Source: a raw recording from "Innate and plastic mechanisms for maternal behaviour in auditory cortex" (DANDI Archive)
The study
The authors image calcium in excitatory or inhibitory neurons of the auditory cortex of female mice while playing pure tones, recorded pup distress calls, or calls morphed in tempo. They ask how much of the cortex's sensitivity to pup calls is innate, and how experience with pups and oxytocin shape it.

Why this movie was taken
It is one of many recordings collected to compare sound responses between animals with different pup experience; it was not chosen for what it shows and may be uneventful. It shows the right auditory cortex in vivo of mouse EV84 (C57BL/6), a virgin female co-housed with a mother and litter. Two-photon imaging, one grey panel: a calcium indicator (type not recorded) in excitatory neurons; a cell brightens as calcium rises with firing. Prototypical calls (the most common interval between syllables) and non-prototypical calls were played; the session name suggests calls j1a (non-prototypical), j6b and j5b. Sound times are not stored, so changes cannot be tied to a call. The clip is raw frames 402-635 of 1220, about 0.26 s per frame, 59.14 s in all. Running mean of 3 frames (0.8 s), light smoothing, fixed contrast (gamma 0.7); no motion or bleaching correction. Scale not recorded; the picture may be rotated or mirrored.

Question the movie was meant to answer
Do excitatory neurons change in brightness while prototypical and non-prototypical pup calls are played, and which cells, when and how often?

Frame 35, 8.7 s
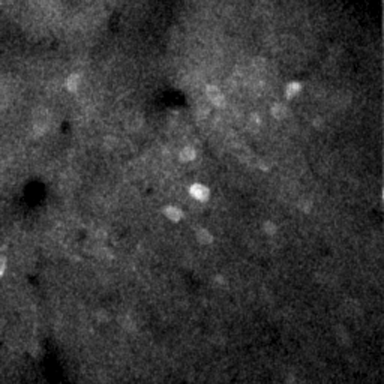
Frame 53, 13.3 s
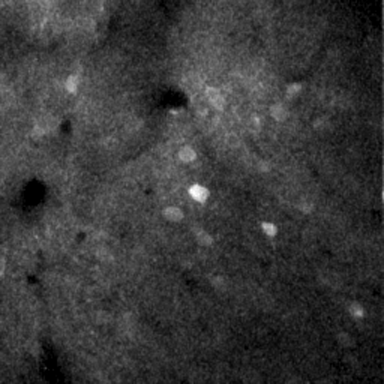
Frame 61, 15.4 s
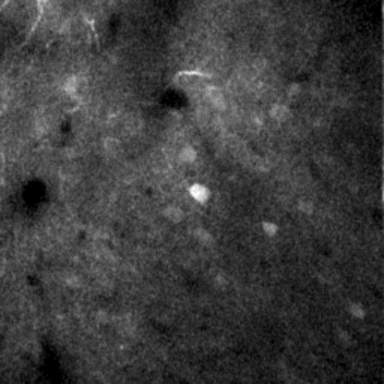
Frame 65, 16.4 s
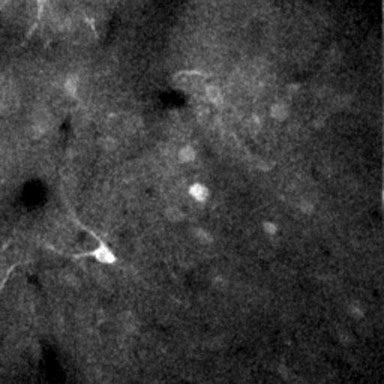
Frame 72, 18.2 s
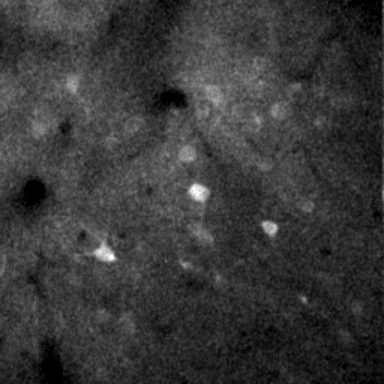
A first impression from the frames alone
The same pair of neurons and the same process segment may be co-active twice, about 36 s apart. Seen: near 4.4-6.9 s the ring-shaped neuron rises again while the neuron beyond the vessel group lights, and a short bright segment shows at 4.9 s. Near 40.4-42.5 s the same two neurons rise again, and a segment at what looks like the same spot, with a similar faint line through the vessel group, is bright at 42.2-42.5 s. Both clear episodes of the vessel-group neuron overlap a ring-neuron burst. Inference: a small co-firing group driven by shared input (a repeated call or spontaneous assembly reactivation), with the segment belonging to one of them or to a third cell. The ring neuron also fires alone or with other cells, so membership would be flexible. Two coincidences can arise by chance.

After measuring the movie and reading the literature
Two neurons and one fibre overlap twice
In one minute of imaging of a mouse's auditory cortex, two nerve cells and one thin fibre brightened together in 2 of 2 episodes of one of the cells, which is borderline compared with shuffled data, so neither chance nor a common drive nor a real group can be picked out.

The deciding tests could not be run: sound times, behaviour and the remaining 81% of the recording are not available. Whether these neurons form a group therefore cannot be told.

What is seen is solid. The neuron beyond the vessel group has two calcium episodes in the minute, and in 2 of 2 the ring-shaped neuron and a short thin fibre are also active. The fibre is the same structure both times: its brightest point stays within about a pixel and the two images correlate at 0.85, against at most 0.21 in control windows. It lights four times, not two, and templates from either episode find the same four events.

The relation is loose from the other side. Only 2 of 5 ring-neuron episodes and 2 of 4 fibre events include the vessel-group neuron; one fibre event accompanies the ring neuron alone and one has no detected onset in either soma. The fibre follows the vessel-group neuron by about one frame, then by about four. A small ring rise at frame 15 would make both episodes begin together, but falls during a 1.3-pixel jump of the picture.

Statistics are split. The named pair gives p=0.006 but was chosen for its overlap; over all 16 cells p=0.79, a weak test because single-event cells dominate. Restricted to 21 pairs of repeating cells, p=0.097, or 0.26 after differencing. The named trio gives p=0.002, and any trio among eight repeating traces p=0.045 at ±4 frames, a window chosen afterwards. I favour coincidence at about 0.45, shared sound or arousal drive at 0.35, and a specific group at 0.15. Small rises in whole-field brightness near both episodes favour shared drive, though active cells may contribute. A 5.1-second rhythm in the onsets is absent from five other movies.

The processing could not create two overlaps 36 s apart, but it matters. The three-frame mean blurs onsets by about a frame, so apparent synchrony within one frame means little. Clipping hides the ring neuron's second peak (74% of pixels at frame 167). One optical plane hides whose fibre it is; a third cell is inference. The excerpt is 19% of the recording. In the one other movie of this field both neurons are silent, which tests nothing.

The source abstract concerns call tempo; the paper was not readable. The nearest opened work, PMC9534770, already describes assemblies in mouse auditory cortex. Only this one trio in one mouse would be new.

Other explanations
1) Shared sound drive, or shared arousal or movement state (about 0.35). For: mean field brightness is raised about 50 units near f15-24 (s.d. 22) and by about 20-30 at f160-166, so both episodes come with a small general rise, although part of it can come from the active cells' own fluorescence; onsets lean towards a 20-frame period (rotation p=0.0075; 0.02 with automatic ROIs). Against: the period was picked after looking; period-scan p=0.099; none of the other five movies shows it (p 0.34-0.91); the pair's onsets mostly miss the preferred phase (x291 at f24 and ring at f164 fit it, others do not).

2) A specific small co-firing group, the first reader's reading (about 0.15). For: 2 of 2 x291 episodes; named-pair p=0.006, trio p=0.002, any-trio p=0.045. Against: only 2 of 5 ring episodes and 2 of 4 segment events; repeating-pair p=0.097-0.26; segment lag changes from 1 to 4 frames.

3) The segment belongs to the ring neuron (about 0.15, for the segment alone, not exclusive). For: 3 of 4 segment onsets lie within 2 frames of a ring onset, p=0.018; r=0.69. Against: lit at f187-190 with no detected ring onset, though the ring trace has a tiny bump near f183-184; dark at f40-43 and f204-207 when the ring neuron fires. Somatic events missing from distal dendrites are ordinary, the reverse is rare (PMC6974354).

4) Motion, bleed-through, clipping or repeated frames (under 0.05): see the f15 caveat and 74% clipping at f167; events have normal decays and the structures are far apart.

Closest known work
Nearest opened: PMC9534770, two-photon imaging of mouse auditory cortex; sound-evoked assemblies differ from ongoing ones when awake. Same tissue and method; up to 1,200 neurons, known sound times, about 30 Hz. What is left as new here: only that one named trio overlapped twice in one pup-experienced mouse.
PMC8376248 (opened): recurring coactive ensembles in mouse visual cortex, coactivity judged by circular shifts as here; far more data.
PMC6017807 (opened): coordinated ensembles in rat A1 by electrophysiology, similar in spontaneous and evoked epochs; anaesthetised.
PMC12685297 (opened): co-tuned auditory neurons fire in different subsets on each repeat, compatible with loose membership; no pup calls.
PMC6974354 (opened): somatic and dendritic calcium events in visual cortex layer 5; bears on the segment.
PMC8387235 (opened): related work on pup calls, oxytocin and auditory cortex by photometry and units; no pair analysis in passages read.
PMC8354639 (not opened; listing): separating signal and noise correlations in two-photon data.

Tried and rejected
My first version said that chance explains the overlap, resting on a family-wise p of 0.79 over 16 cells. Checking showed that this null is dominated by single-event cells, that the segment was missing from the event test (its list was empty at 6 s.d.), and that I had omitted the small ring rise at f15 and so overstated a change of order. Rerunning with repeating cells and the segment gave borderline values, so that claim and the claim of reversed order are withdrawn.
Also rejected: a common 20-frame clock (main movie only); whole-box correlation of the upper line (r=0.04), dominated by a neighbouring cell and replaced by a line ROI.

